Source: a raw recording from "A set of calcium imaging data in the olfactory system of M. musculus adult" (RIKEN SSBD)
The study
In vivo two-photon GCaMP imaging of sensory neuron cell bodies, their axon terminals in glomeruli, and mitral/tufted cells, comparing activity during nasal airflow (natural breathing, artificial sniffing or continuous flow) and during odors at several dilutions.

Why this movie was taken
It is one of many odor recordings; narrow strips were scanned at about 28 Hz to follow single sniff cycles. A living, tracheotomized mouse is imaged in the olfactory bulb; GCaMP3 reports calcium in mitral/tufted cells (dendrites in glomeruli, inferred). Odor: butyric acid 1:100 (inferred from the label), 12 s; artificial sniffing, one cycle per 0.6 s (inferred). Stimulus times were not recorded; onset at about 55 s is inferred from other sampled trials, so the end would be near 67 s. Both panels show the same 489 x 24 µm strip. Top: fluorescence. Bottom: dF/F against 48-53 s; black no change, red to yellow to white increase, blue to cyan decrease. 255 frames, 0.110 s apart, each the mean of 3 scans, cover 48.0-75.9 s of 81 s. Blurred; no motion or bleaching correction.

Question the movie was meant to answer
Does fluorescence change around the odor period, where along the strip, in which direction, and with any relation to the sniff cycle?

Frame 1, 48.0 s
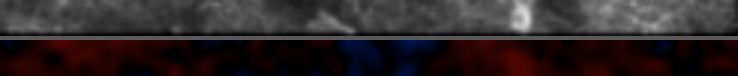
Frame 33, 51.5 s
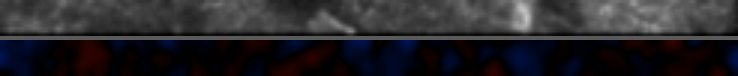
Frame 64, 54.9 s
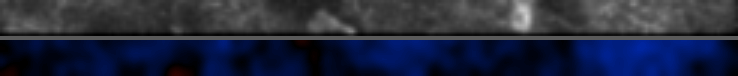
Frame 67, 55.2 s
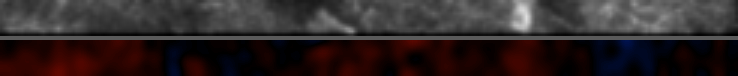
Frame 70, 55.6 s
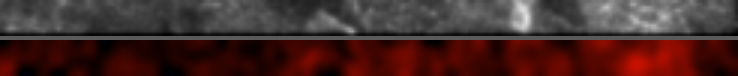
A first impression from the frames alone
Glomerular regions may follow the clean-air sniff at different phases, with the central stretch lagging. The notes treat the resting rhythm as nearly synchronous and describe the central stretch as variably low or high. Read together, the sampled frames suggest an order. When the rhythm is rising (48.0, 52.7, 55.1 s), both ends of the strip are above baseline while the central stretch is still low. When it is falling or just past a peak (51.2, 53.5, 54.4 s), parts of the central stretch or its border stay raised, and at 53.5 s it is the highest region. At full troughs (49.5, 52.0 s) nearly everything is low. A lag of about one sample (0.1 s) would explain both the early low and the late high. Sniff-phase differences between mitral and tufted cells are known from other work. A fixed phase map among neighbouring glomeruli driven by airflow without odor would mean that airflow itself is given a timing code. This is inference from a few small, noisy deviations; a spontaneous event at 53.4-54.2 s could account for one of them.

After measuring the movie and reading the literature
Clean-air sniff rhythm is nearly synchronous across strip
Before the odor, all parts of this strip of mouse olfactory bulb brighten together about every 0.6 s; the middle stretch does not trail both sides by 0.1 s in any of four trials, although timing differences of roughly 10-30 ms between some parts do appear.

The tests that would show an airflow timing code, namely no airflow, sensory axons, varied sniff length and the 28 Hz traces, could not be run. What can be tested is whether the central stretch trails its flanks before odor.

Before odor, every region of this strip pulses near 1.67 Hz in 4 of 4 trials. The reader saw the central stretch low at 48.0 and 52.7 s and high at 53.5 s, and suggested a lag of about 0.1 s. Those stills are read correctly, but at 55.1 s the right patch is below baseline, contrary to the description.

Measured on all 64 pre-odor frames, the whole central stretch is -10, +10, -3 and +3 ms from its flanks in trials 2 to 5. Only the main movie excludes zero, with a lag a tenth of that proposed, and no upper limit passes 24 ms. Relative to the left tufts it is 10-17 ms earlier in all four trials. An injected 110 ms lag is recovered within about 6 ms in all four. At the two most persuasive stills, the fitted lag predicts about a tenth of the difference seen, and a fixed phase difference explains 1-5% of the variance. I conclude that the stills caught irregular central cycles, with a small contribution from a real offset in the main movie.

Some evidence goes against full synchrony. In the main movie the left half of the central stretch lags the patch by 34 ms. During odor, outside the claimed frames, the whole stretch lags the flanks by 13, 19, 29 and 7 ms, three of four excluding zero. Before odor, left tufts follow the right half of the central stretch by 23-25 ms in 4 of 4 trials, but I picked this pair after comparing many; during odor the lag falls to -8, 3 and 7 ms in three trials. Left minus patch does not survive correction for choosing among pairs. A timing order of 10-30 ms in this one field is therefore plausible, not established.

Motion, scan order along the strip and three-scan averaging do not produce these offsets. Out-of-focus signal was not tested; mixing could hide differences.

The nearest paper I opened, PMC7378796, already maps preferred sniff phase across glomeruli without applied odor. The probable source, Iwata et al. 2017, is titled for mechanosensory phase coding but could not be opened. What remains new is at most a small, post hoc timing order in one field; its cause is untested.

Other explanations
1) Fixed 0.1 s central lag behind both flanks before odor: under 2%; largest upper limit for the whole stretch is 24 ms.
2) Small regional order, about 10-30 ms (6-18 degrees): about 60% as a property of this field. For: left later than the right half of the central stretch in 4 of 4 trials. Against: chosen after comparing regions; max-statistic sign-flip gives 6/16 for left-patch, and four trials cannot give strong corrected evidence. Two-cycle windows go negative in 7 of 48 for left-patch and 5 of 48 for soma-patch. T2 left-right interval includes zero. During odor T2 left-right is -6 ms, and left minus right-half-central falls to -8, 3, 7 in T2-T4, 25 in T5. Order correlation with T3 is 0.67, 0.49, 0.87. Cause (glomerulus, cell type, indicator kinetics) untested.
3) Scan order: unlikely for left-right; rows differ by 11-15 ms but the pattern along x is not monotonic.
4) Motion: unlikely; 0.003-0.016 um at 1.67 Hz, lags survive removal.
5) Three-scan averaging: does not bias lag in simulation. 
6) Neuropil or out-of-focus signal: not tested; mixing would shrink differences between regions.

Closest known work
PMC7378796 (opened), nearest: same - sniff-locked calcium signals without applied odor, with preferred phase plotted for sensory-axon glomeruli, and sniff-locking of mitral and tufted cells; differs - natural breathing, GCaMP6f, no neighbour-by-neighbour lag in dendritic glomeruli. Left as new: only the possible 10-30 ms order in this field.
PMC6597857 (opened): same - artificial inhalation, two-photon imaging of mitral/tufted cells; differs - clean-air responses too rare to compare latency (9.5% of superficial tufted, no mitral cells); cites Fukunaga 2012/2014 for clean-air timing by cell type.
PMC13116878 (opened): same - glomerulus-specific, airflow-dependent activity; differs - basal level, not phase.
Iwata et al. 2017 (no PMC id, not opened): direct precedent by title and recollection only.

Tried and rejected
Could not be run: original 28 Hz traces, sensory-axon imaging of the same glomeruli, varied sniff duration, no-airflow control. Rejected as causes: motion, scan order along x, wrong period, three-scan averaging. Mixed: two-cycle windows of left-half-central minus patch are positive in 12 of 12 windows in T3 but change sign in T2, T4 and T5; peak cross-correlation gives -5, 34, 12, 22 ms for the same pair. Max-statistic correction removes significance from left-patch. First pass measured only the left half of the central stretch; the whole stretch was added in a check. First motion script failed and was replaced. Fits are weaker in some odor and post-odor windows.

